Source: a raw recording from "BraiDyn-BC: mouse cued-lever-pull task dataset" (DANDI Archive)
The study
Wide-field calcium imaging of mouse dorsal cortex was combined with behavioural measurements over 15 sessions of learning a tone-cued lever pull for water. The same mice were also imaged at rest and, after training, under anaesthesia during sensory stimulation. The dataset was made to relate cortex-wide activity to movement and learning, and to study sensory-driven activity.

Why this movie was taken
It is one excerpt of many, not chosen for its content. Head-fixed, anaesthetised male mouse VG1-GC#48 (VGluT1-Cre::Ai162, 200 days old) expresses GCaMP6s in excitatory neurons, imaged through intact skull; the signal is population activity, not single cells. Olfactory bulbs at top, visual cortex at bottom, left hemisphere on the left (the picture may be rotated or mirrored). Left panel: blue-excited fluorescence, fixed contrast. Right panel: blue minus violet dF/F, brighter = more active, against each pixel's 25th percentile in this clip, -5.8% (black) to +17.8% (white); some blood-flow signal may remain on vessels. 199 frames, 0 to 59.4 s, about 0.3 s apart, each averaging 9 raw frames, so faster changes are blurred. Scale not recorded. Stimuli: right whisker pad 3.8-4.8, 32.0-33.0, 58.2-59.2 s; flashing light to left eye 14.4-15.4, 41.3-42.3 s; white noise 22.9-23.9, 49.8-50.8 s. No behavioural video.

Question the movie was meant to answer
Does activity across the dorsal cortex change with each kind of stimulus, and if so where and when, and what happens between stimuli?

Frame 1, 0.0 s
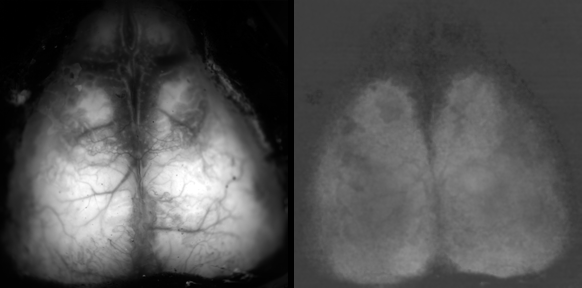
The dorsal cortex of this anaesthetised mouse is already mildly active before any stimulus: both hemispheres sit a few percent above their low-activity reference in dF/F. The signal comes from VGluT1-expressing excitatory neurons, whose spiking and synaptic input admit calcium that GCaMP6s binds. Each pixel pools many cells and their processes, weighted toward the upper layers, and the sensor's slow decay stretches brief bursts to around a second.

Sensory input normally reaches this sheet through thalamus, mostly crossed. Right whisker deflection should drive left barrel cortex, light to the left eye mainly right visual cortex, and noise the auditory cortex at the far lateral edge, where the view is poor. Callosal and corticocortical axons can then spread activity between areas and hemispheres. The experiment asks whether such responses stand out from ongoing activity.

Here the elevation is broad and roughly bilateral, slightly stronger in posteromedial cortex on both sides and in a soft patch of right parietal or medial somatosensory cortex. With the first whisker stimulus almost 4 s away, this is spontaneous. Under anaesthesia, cortex often alternates between widespread active and silent states, so this may be part of one such event, but one frame cannot show whether it is rising or fading. The dark midline follows the sagittal sinus, so blood probably shapes the signal there.

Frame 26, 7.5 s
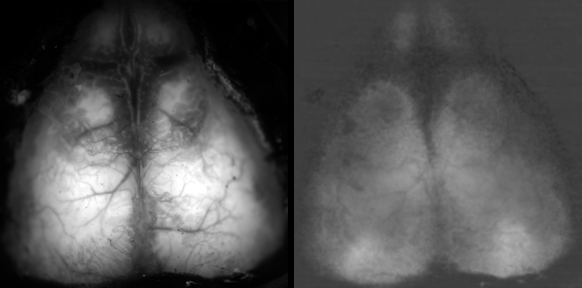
The cortex is cycling quickly between widespread active and quiet states, which supports the earlier guess of spontaneous alternation. Active states spanning both hemispheres peak at 0.3, 1.5, 2.7, 4.2, 5.7 and 7.5 s. The one at 4.2 s is already rising at 3.6 s, before whisker deflection, so touch did not start it.

A local response stands out on top of it. Excitatory neurons in a compact left posterolateral patch exceed their surroundings by about 1% at 3.9 s and 3% at 4.5 s, stay active as the rest of cortex quiets at 4.8–5.1 s, and fade over the next second. The mirror site on the right shows no such focus. Side, place and timing fit crossed thalamic input to barrel cortex.

A spot in right medial somatosensory cortex was visible before the stimulus, so it is probably ongoing. After silence at 6.6 s, posteromedial and visual cortex recover first at 6.9 s and activity reaches frontal cortex by 7.5 s, so this state runs back to front. The olfactory bulbs begin to brighten just after deflection starts and stay raised, perhaps through air flow at the nose, arousal or residual blood-flow signal.

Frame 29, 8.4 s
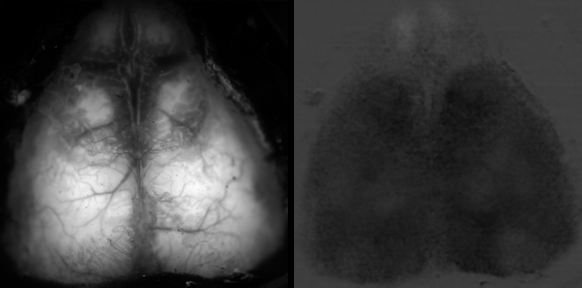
The excitatory network shuts down across both hemispheres within about a second, ending the spontaneous active episode. At 7.8 s frontal and posteromedial cortex have already faded, while paired patches in medial parietal or somatosensory cortex and the two visual areas hold on. By 8.1 s only faint traces of these remain, and by 8.4 s nearly the whole dorsal cortex is below its reference. Such a rapid, bilateral fall suggests that cells stopped firing almost together and GCaMP6s is releasing its calcium. Lingering patches may simply have started higher. In other anaesthetised cortex, adaptation currents, synaptic depression and inhibition help end active states; any could act here.

No stimulus is on, so this is ongoing dynamics. The olfactory bulbs stay slightly elevated, most clearly on the left, again suggesting separate drive. The frontal midline is now brighter than flanking cortex, so its earlier darkness may largely reflect weak neuronal signal over the sinus rather than a blood change.

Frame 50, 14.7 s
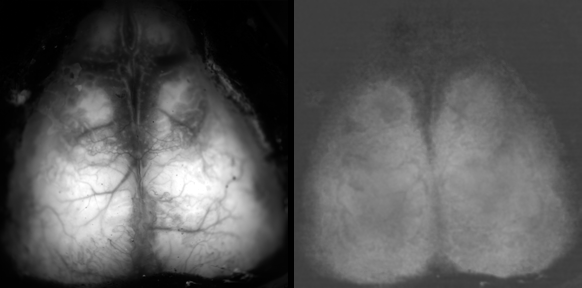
The excitatory network keeps alternating between shared activity and silence, and it is active again 0.3 s after the light flash began. At 9.6 s, frontal cortex and a lateral band on both sides lead while parietal and visual areas fall to their lowest yet. By 10.2 s activity covers both hemispheres and is strongest in the two visual areas. The same order repeats from 11.7 s, when frontal and anterolateral neurons rise above posterior silence, to 12.6 s. That order suggests a front-to-back slow wave, as reported for most spontaneous slow waves in other anaesthetised or sedated mouse cortex (PMC9722264), probably carried by corticocortical axons and thalamic loops.

Successive states peak at 10.2 and 12.6 s, about 2.4 s apart, with deep silence at 11.4 and 13.8 s.

The present activity spans both hemispheres without a distinct peak in right visual cortex. Medial and frontal neurons were already rising at 14.1 s, before the flash, so light did not start this state, though it could have added to it. The olfactory bulbs do not follow the cortical cycle, which suggests they are driven separately.

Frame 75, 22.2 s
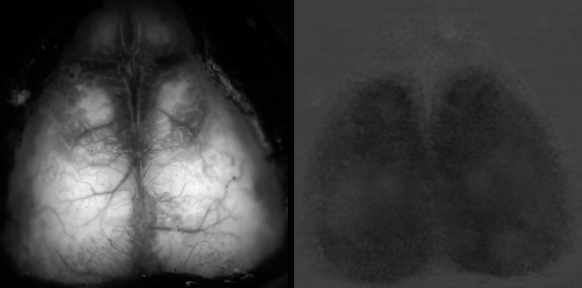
Right visual cortex now gives a clear candidate response to the left-eye flash. Its excess over the left is small during the flash. At 15.6 s, about 1.2 s after flash onset and just after its end, right visual neurons stay at about 4% while the rest of cortex falls near reference. At 15.9 s they climb to nearly 10%, about twice the left, with somatosensory cortex quiet. Activity then spreads over both hemispheres by 16.5 s, so this state starts in right visual cortex. The side fits crossed retinal input through thalamus, and the delay suggests an off response or a thalamocortical rebound; GCaMP6s decay alone would not produce the second rise.

Ongoing activity then takes over, with bilateral states peaking about every 1.5 s, at 18.0, 19.5 and 21.0 s. Frontal cortex leads the last two, at 18.6–18.9 and 20.4 s, before posterior areas join, so these are separate front-to-back waves. Near silence at 22.2 s precedes the noise, so the sound cannot have caused it.

The olfactory bulbs rise slowly over about 4 s and stay raised through these cycles, so they still do not follow the cortical rhythm.

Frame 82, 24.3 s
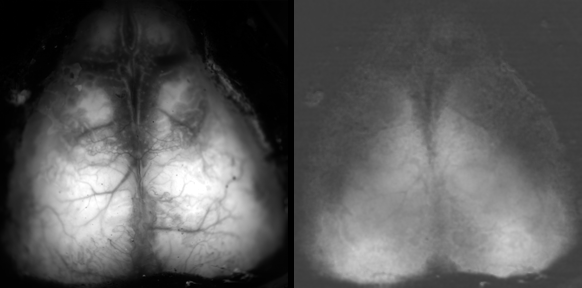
A full slow wave now sweeps through the excitatory network from front to back, the clearest case so far. Both hemispheres are deeply silent until 22.8 s. By 23.4 s, paired frontal areas and a fainter lateral band are active while the visual areas remain near their lowest. Activity spreads through medial and parietal cortex at 23.7 s and covers most of both hemispheres at 24.0 s. At 24.3 s anterolateral neurons are fading and frontal activity has stopped growing, while medial cortex and especially both visual areas are strongest. Each region therefore seems to have its own brief active state, starting and often ending later toward the back, probably relayed by corticocortical axons and thalamic loops.

The wave begins within half a second of noise onset, so sound may have triggered it. It also ends the longest pause so far, 3.6 s between peaks, when a rested network might restart unaided. No distinct auditory focus appears at the lateral edges, and the pattern resembles the unstimulated wave at 9.6–10.2 s. Visual activity without light is strong but matched on the two sides, unlike the right-led activity after the flash.

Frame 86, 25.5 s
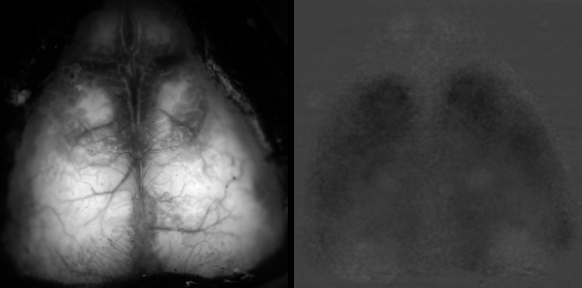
The wave completes its passage and the excitatory network falls silent, with silence also travelling roughly front to back. Medial, parietal and visual neurons are most active at 24.6 s, though faint relief along vessels and the bone edge suggests slight movement, perhaps a breath, adding to that peak. By 25.2 s frontal cortex and the lateral bands are well below reference, while visual areas and paired medial parietal or somatosensory patches, clearest on the right, still hold calcium. By 25.5 s only traces remain.

The paired patches also lingered at 7.8 s. Here they were not clearly brighter at the peak than medial cortex just ahead, yet outlasted it, which weakens the earlier idea that they simply started higher. Their cells probably stop firing later, perhaps sustained by local or thalamic input.

The noise ended at 23.9 s, and no auditory focus follows, so this still looks like ongoing rhythm, possibly advanced by sound.

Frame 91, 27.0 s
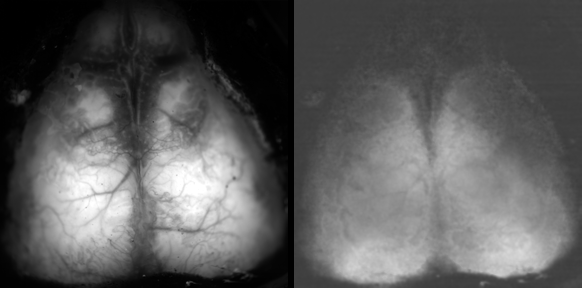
The excitatory network launches another front-to-back slow wave, with no stimulus for over 2 s. Anterolateral neurons begin to rise at 25.8 s, faintly and more clearly on the right, and by 26.1 s frontal and anterolateral cortex are active on both sides while posterior cortex is at its lowest. By 26.4 s posteromedial cortex, probably retrosplenial, is active ahead of the parietal and visual areas beside it, suggesting a medial corticocortical route. Nearly all of both hemispheres is active at 26.7 s. By 27.0 s anterolateral cells are already fading as visual areas peak.

The paired medial parietal or somatosensory patches, last to quiet earlier, are among the last to activate, so their lingering probably reflects a phase delay more than the sustained firing I suggested.

This near-repeat of the 23.4–24.3 s sequence weakens the case that noise triggered that wave. Frontal onsets are about 2.7 s apart here, against about 1.5 s between states at 18.0–21.0 s, so the rhythm is loose.

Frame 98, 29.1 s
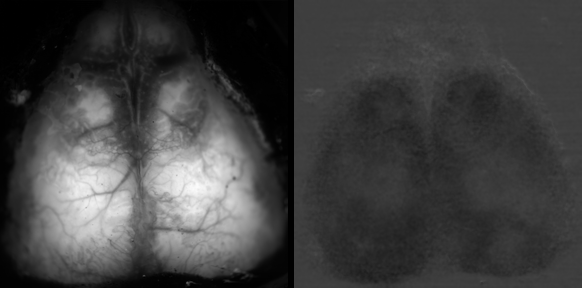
The excitatory network prolongs this active state with a second surge before both hemispheres fall silent. As visual activity fades after 27.0 s, the paired medial parietal or somatosensory patches keep rising and become the strongest sites by 27.6 s. Anterolateral cortex is weak then, but at 27.9 s activity surges in all regions together: the patches reach 13%, visual cortex recovers, and frontal and anterolateral neurons rise again, frontal ones more strongly on the left. The surge has no leading edge at this frame rate. The still-active patches may have re-ignited the network, or activity may have re-entered through corticocortical or thalamic loops.

The shutdown is fast: activity weakens everywhere by 28.5 s, and only traces remain in the patches and right visual cortex at 28.8 s. Posteromedial cortex is already near reference by then, no later than frontal cortex, so silence does not simply travel front to back here. Adaptation or synaptic depression could end the state.

The patches' own late peak means I was too quick to favour phase delay over sustained local firing. With no stimulus on, the rhythm itself varies in duration and route.

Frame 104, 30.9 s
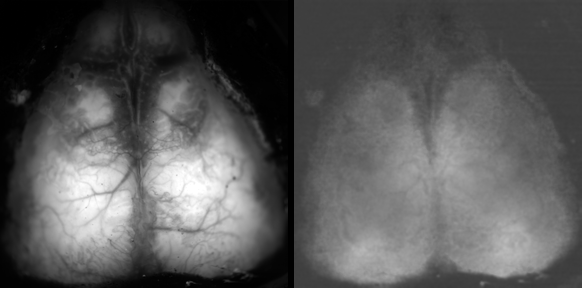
The excitatory network starts its next active state from the middle of each hemisphere instead of the front. Silence first deepens until 30.0 s, probably as GCaMP6s releases its remaining calcium and few cells fire. By 30.3 s the paired medial parietal or somatosensory patches are rising together, larger on the right, where a faint rise may already be present at 30.0 s. Frontal and visual areas are still well below reference. At 30.6 s activity spans medial, parietal and posterior cortex with frontal cortex lagging, and by 30.9 s frontal neurons have joined while both visual areas are strongest.

Activity therefore spreads both forward and backward, so front-to-back travel is common here but not fixed. The patches were among the last to quiet, so they may have recovered differently or received thalamic drive; their near-simultaneous start suggests callosal or shared subcortical coupling. Whisker stimulation is still about a second away, so activity in somatosensory cortex is not by itself evidence of touch.

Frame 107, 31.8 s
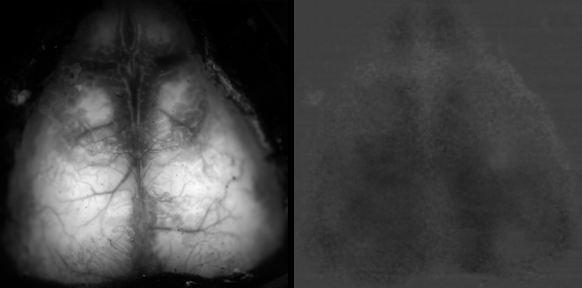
The excitatory network ends its mid-hemisphere-led active state, and the areas that activated early also quiet early. At 31.2 s frontal and anterolateral neurons are at their strongest on both sides, while medial and parietal cortex has already weakened and visual areas, especially the right, hold on. By 31.5 s activity has dropped almost everywhere, leaving faint frontal signal, right visual cortex and a patch in right somatosensory or parietal cortex. By 31.8 s both hemispheres are mostly below reference, lowest in medial parietal cortex, with only traces of the two right-sided sites.

Silence therefore follows roughly the order of activation, so each region probably limits its own active state, perhaps through adaptation or synaptic depression. The lingering right sites do not fit timing alone and may reflect stronger local or thalamic drive.

Whisker deflection begins about 0.2 s from now. Left barrel cortex is quiet, a favourable baseline, but the rhythm could soon bring another spontaneous active state.

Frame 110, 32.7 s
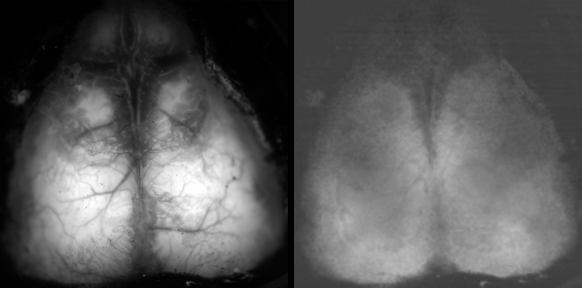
Left posterolateral cortex responds to whisker deflection again, and a global active state starts with it. At 32.1 s, within about 0.3 s of deflection onset, most of both hemispheres is still at or below reference, but excitatory neurons at the same left site as after the first touch are already just above it and are the most active cortical site. Their excess over the surroundings grows to about 1.3% at 32.4 s and 1.8% at 32.7 s, while the mirror site on the right stays without a focus. This fits crossed thalamic input to barrel cortex.

By 32.4 s frontal, medial, parietal and visual neurons are active together, and at 32.7 s they are stronger, highest in visual cortex and along the medial strip. Touch may have triggered this global state, since thalamic input can tip a silent, recovered network into activity. A spontaneous state could also arise after so short a silence, so the local focus is better evidence of touch than the global one.

A left somatosensory site lateral to the medial patch lags behind its surroundings, perhaps through inhibition or incomplete recovery.

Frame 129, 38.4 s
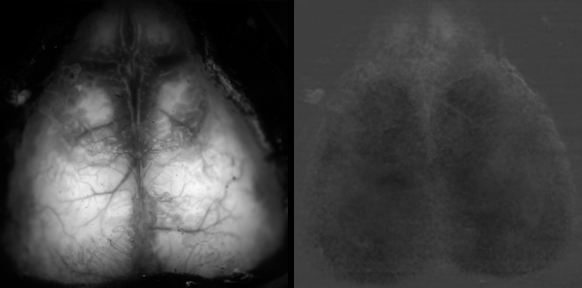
The excitatory network leaves the touch-associated state and resumes cycling, while left posterolateral cortex keeps its whisker response longest. At 33.0 s, as deflection ends, this focus exceeds its surroundings most, by about 2%. At 33.3 s it is the most active site, at about 4% against less than 2% at its mirror site, and it is still distinct at 33.6 s, when the medial parietal or somatosensory areas are the quietest on both sides. The same site behaved alike after the first touch, so a crossed barrel response is well supported.

States then recur about every 1.5–1.8 s without a stimulus. Both visual areas lead in strength by 34.5 s, and at 35.7 s activity across both hemispheres exceeds that during touch, so the size of an active state is poor evidence of a sensory response. At 36.6 s frontal and anterolateral neurons are silent while visual cortex still fades. Posterior and medial cortex then recover before frontal cortex, at 36.9–37.2 s, and a broad state at 37.5 s gives way to silence by 38.4 s.

The olfactory bulbs brightened as deflection began, as in the first trial, and stay raised throughout.

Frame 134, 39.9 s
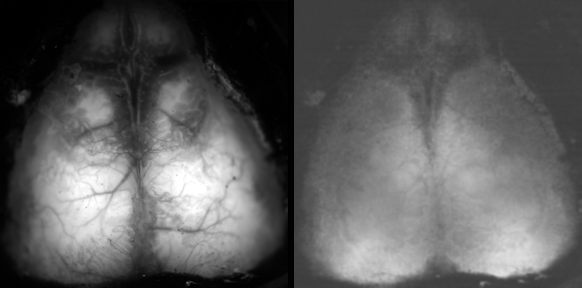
The excitatory network runs another front-to-back slow wave, with no stimulus on. Silence deepens until 38.7 s, when a faint anterolateral rise may already be present, and by 39.0 s frontal and anterolateral neurons are active on both sides while visual areas are at their lowest. Posteromedial, probably retrosplenial, cortex is active by 39.3 s ahead of the visual areas beside it, as at 26.4 s, which strengthens the case for a medial corticocortical route. Nearly all of both hemispheres is active at 39.6 s. By 39.9 s frontal and anterolateral cells are fading while medial cortex and especially both visual areas strengthen.

The right medial parietal or somatosensory patch stands out by 39.0 s, before its left partner, so it can join a front-led wave early and one side can lead. Local excitability or thalamic input probably sets its timing.

Visual cortex is strongly active over a second before the next flash, so any light response must be judged against this rhythm.

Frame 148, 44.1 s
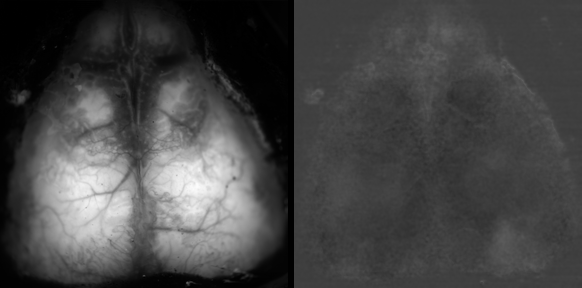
Right visual cortex again reactivates after the flash, on much the same delay as before, making this a well-supported light effect. Before the flash the ongoing wave surges, with frontal cortex and the medial parietal or somatosensory patches active at 40.5 s. Visual cortex is already strong on both sides at 41.1 s, just before light, with the right exceeding the left. The peak at 41.4 s, where right visual cortex fills the dF/F range, is therefore mainly spontaneous, perhaps with early crossed thalamic drive added.

What follows is more telling. At 41.7 s right visual cortex stays near the top of the range as the left falls. Both fade by 42.3 s, but at 42.6 s, about 1.3 s after flash onset, right visual neurons rise again while frontal cortex drops below reference. At 42.9 s they reach nearly 13% against about 8% on the left, and both hemispheres join by 43.2 s. A trace survives near silence at 44.1 s.

The first flash was also followed by a right-led rise at about 1.2–1.5 s, so an off response or thalamocortical rebound fits better than residual calcium. The right excess before this flash shows that bias alone is weaker evidence than this repeated timing.

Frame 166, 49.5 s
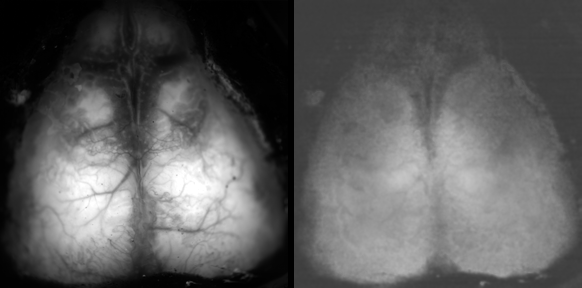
The excitatory network cycles without any stimulus, and the medial parietal or somatosensory patches twice start the next state. At 45.0 s both hemispheres are only weakly active, with the patches among the quietest sites, especially on the right. By 45.6–45.9 s activity is broad, with compact foci in both visual areas more than 3 s after the flash ended. A focus alone is therefore weak evidence of light; these foci are nearly matched, perhaps through callosal or thalamic coupling, unlike the right-led rises after both flashes.

Silence deepens until 47.1 s. At 47.4 s the patches rise together, larger on the right, while frontal and visual areas are still well below reference, and a medial and posterior state at 47.7 s becomes broad by 48.0 s. As this fades at 48.6 s the right patch stands out, and at 48.9 s both patches are rising or holding while most of cortex falls. By 49.2 s they dominate, and by 49.5 s they lead a strong bilateral state, 0.3 s before noise, so sound cannot have started it.

Two starts in succession from the patches, like that at 30.3 s, suggest that their cells recover early or receive their own thalamic drive.

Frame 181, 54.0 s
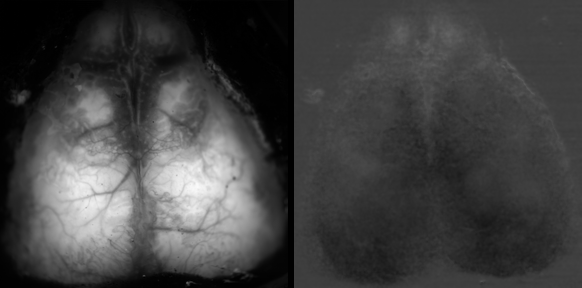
The excitatory network stays at least partly active through the noise and for over 2 s beyond, then falls silent. The state already under way at 49.5 s peaks at 49.8 s, weakens by 50.4 s while noise continues, then surges across both hemispheres at 51.0 s, strongest in visual cortex. At 51.9 s posterior cortex is back near reference while frontal and anterolateral neurons start another front-to-back wave, which reaches visual cortex by 52.5–52.8 s. Whole-cortex silence does not appear between these surges. Sound may have helped sustain activity, but no auditory focus appears at the lateral edges, and unstimulated states also surged twice.

A left somatosensory site lateral to the medial patch stays below its surroundings at 49.8–51.0 s. The same site lagged during the second touch, so this lag is not specific to whisker input.

The right medial parietal or somatosensory patch is less active than its surroundings at 52.5 s, yet lasts as they fade at 53.4 s. This fits cells that join late and quiet late, probably through local or thalamic timing.

By 54.0 s posteromedial and visual neurons are lowest while frontal cortex is less depressed, so silence again need not travel front to back. The olfactory bulbs rise slowly through these surges without following them.

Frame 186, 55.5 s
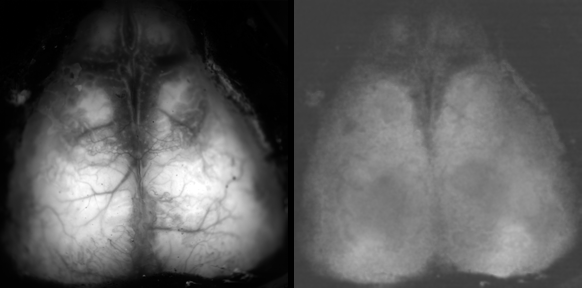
The excitatory network launches another front-to-back slow wave, over 3 s after the noise ended. Silence deepens until 54.3 s, and by 54.6 s frontal and anterolateral neurons are rising on both sides while posterior cortex is at its lowest. Posteromedial, probably retrosplenial, cortex is active by 54.9 s ahead of the visual areas beside it. This third such sequence makes a medial corticocortical route more likely, although shared thalamic drive could give the same order. Nearly all of both hemispheres is active by 55.2 s, and visual areas are strongest at 55.5 s.

The paired medial parietal or somatosensory patches lag together, perhaps because their cells are still recovering or receive later thalamic input.

The right visual focus exceeds the left by only about 1% here, against about 5% in the rises after both flashes, so without light the two sides stay nearly matched in this wave. A faint left lateral spot at 54.3 s lies well in front of the site active after touch, which shows no local excess now, so it does not weaken the whisker responses seen there.

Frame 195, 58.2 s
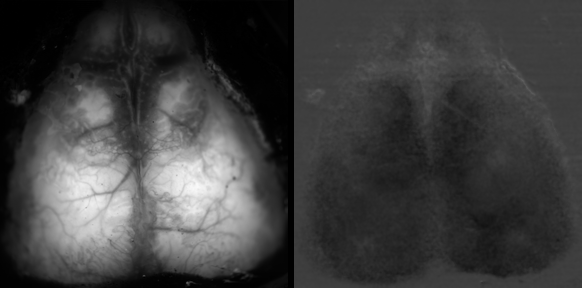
The medial parietal or somatosensory patches fire out of step with the rest of the excitatory network and again start the next state. At 55.8 s they are among the quietest sites while frontal and visual neurons remain active, and at 56.1 s they are near reference. At 56.4 s they rise on both sides, more strongly on the right, while almost all other cortex is still fading. Activity covers medial, frontal and visual cortex at 56.7 s and peaks across both hemispheres at 57.0 s, so the patches lead this state as at 30.3, 47.4 and 48.9 s. Having taken little part in the preceding wave, their cells may be less adapted and so ready to fire when others stop.

The shutdown is rapid. At 57.6 s compact foci in both visual areas outlast most cortex without light, stronger on the left. Persistence alone is therefore weak evidence of a flash response, whereas the delayed right-led rise after both flashes is not copied here.

Both hemispheres are deeply silent at 58.2 s, just as whisker deflection begins. Left barrel cortex shows no response yet, leaving a favourable baseline.

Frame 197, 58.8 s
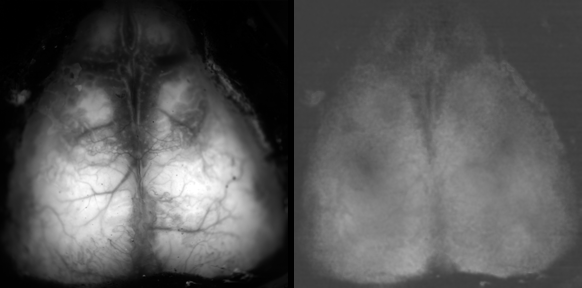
Left posterolateral cortex responds to the third whisker deflection as the whole network leaves silence. At 58.5 s, about 0.3 s after deflection begins, excitatory neurons at the site active after both earlier touches reach about 2.4%, against less than 1% at the mirror site on the right, and they exceed their surroundings by 0.6%, rising to 1.3% at 58.8 s. Posteromedial and medial cortex rise at the same time, so the site is among the first but not alone. A compact focus at the same place in three of three trials supports crossed thalamic input to barrel cortex.

Frontal, medial, parietal and visual neurons on both sides also rise together from deep silence, with no front-to-back order, repeating the behaviour at 32.4 s. Two such onsets soon after touch suggest that thalamic input can tip a silent, recovered network into an active state, though a rhythm that restarts after short silences could still match by chance.

A left somatosensory site lateral to the medial patch lags, as during the second touch. It also lagged at 49.8–51.0 s without touch, so the lag probably reflects local recovery more than whisker-driven inhibition.

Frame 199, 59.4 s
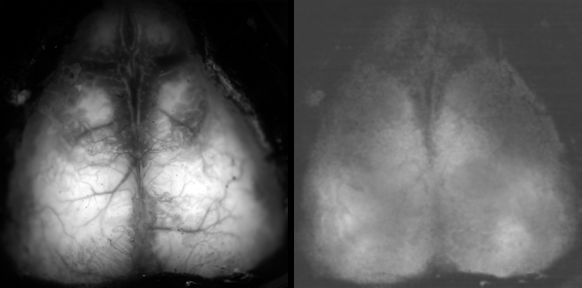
The touch-associated state is now breaking up by region, while left posterolateral cortex continues its whisker response. By 59.1 s excitatory neurons have strengthened along the medial strip and in both visual areas. By 59.4 s frontal and anterolateral cells are weakening, so silencing again seems to begin at the front although the onset looked nearly simultaneous. The left medial parietal or somatosensory patch remains active, while its right counterpart is slightly weaker.

The left posterolateral focus has strengthened and broadened, reaching about 11% against 8% at the mirror site and exceeding its surroundings by about 2%. It lies in front of and lateral to a separate left focus that matches the right visual one, so it is not part of the paired visual activity. The site formed a focus of similar size after all three touches and reached no more than about 1% above its surroundings away from touch, which fits crossed thalamic input to barrel cortex. Lateral cortex on both sides also holds weaker spots, perhaps from secondary somatosensory recruitment.

The clip ends mid-state. The local touch response stands out from the slow rhythm; the global activation around it is harder to attribute.

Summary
The excitatory network of this anaesthetised cortex alternates between shared activity and silence or near silence, with active states typically every 1.8 s (1.2–3.6 s) whether or not a stimulus is given. GCaMP6s reports population calcium, so each state probably reflects neurons that recruit one another through corticocortical, callosal and thalamic loops, then stop through adaptation, synaptic depression or inhibition.

Several states travelled from frontal and anterolateral cortex to visual cortex (23.4–24.3, 25.8–27.0, 38.7–39.9, 51.9–52.8, 54.3–55.5 s), the direction most spontaneous slow waves take in other mice (PMC9722264). Others began in paired medial parietal or somatosensory patches (30.3, 47.4, 48.9, 56.4 s) or in posterior cortex (6.9 s). Silence often followed the order of activation, but not always (28.8, 54.0 s).

On top of this rhythm, left posterolateral cortex formed a compact focus after every touch, and right visual cortex led a delayed rise after both flashes.

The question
Yes for touch and probably for light; noise is unresolved. For touch, a left posterolateral focus, probably barrel cortex, exceeded its surroundings by 2–3% (peaks at 4.5 and 33.0 s, still rising at 59.4 s) and by no more than about 1% away from touch. The right mirror site formed no such focus. Another recording of this mouse shows the same focus after both of its touches. Global states began with the later two touches (32.4, 58.5 s), but the first was already rising before touch.

For light, right visual cortex rose ahead of the left at 15.6–15.9 and 42.6–42.9 s, 1.2–1.6 s after flash onset, by about 5%. Foci without light (45.9, 55.5, 57.6 s) were nearly matched or left-biased, but a right excess also preceded the second flash (40.8 s).

Noise gave no auditory focus; a wave followed the first within 0.5 s, but activity preceded the second (49.5 s).

Between stimuli, cortex-wide slow activity continues and can exceed activity during touch (35.7 s). Two or three trials per stimulus limit all of this.

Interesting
1. The medial parietal or somatosensory patches run out of step: quiet at 55.8 s while other areas are active, then first to rise at 56.4 s, as at 30.3, 47.4 and 48.9 s. They may have distinct thalamic input or recovery. The phase difference is well supported, its cause is not. Map them by limb stimulation, then record there and in thalamus while silencing either.

2. Posteromedial, probably retrosplenial, cortex became active before neighbouring visual areas in three front-led waves (26.4, 39.3, 54.9 s). This suggests a medial corticocortical route; I am moderately sure of the order, less of the route. Faster imaging with local silencing of medial frontal or retrosplenial cortex could separate relay from shared thalamic drive.

3. The clearest light effect comes late: right visual cortex rises again just after the flash ends and seems to seed a bilateral state. This could be an off response or a thalamocortical rebound. My confidence is moderate with two flashes. Vary flash length: an off response should follow the end of the flash, a rebound should keep its delay from onset. Include sham trials at matched phases of the rhythm.

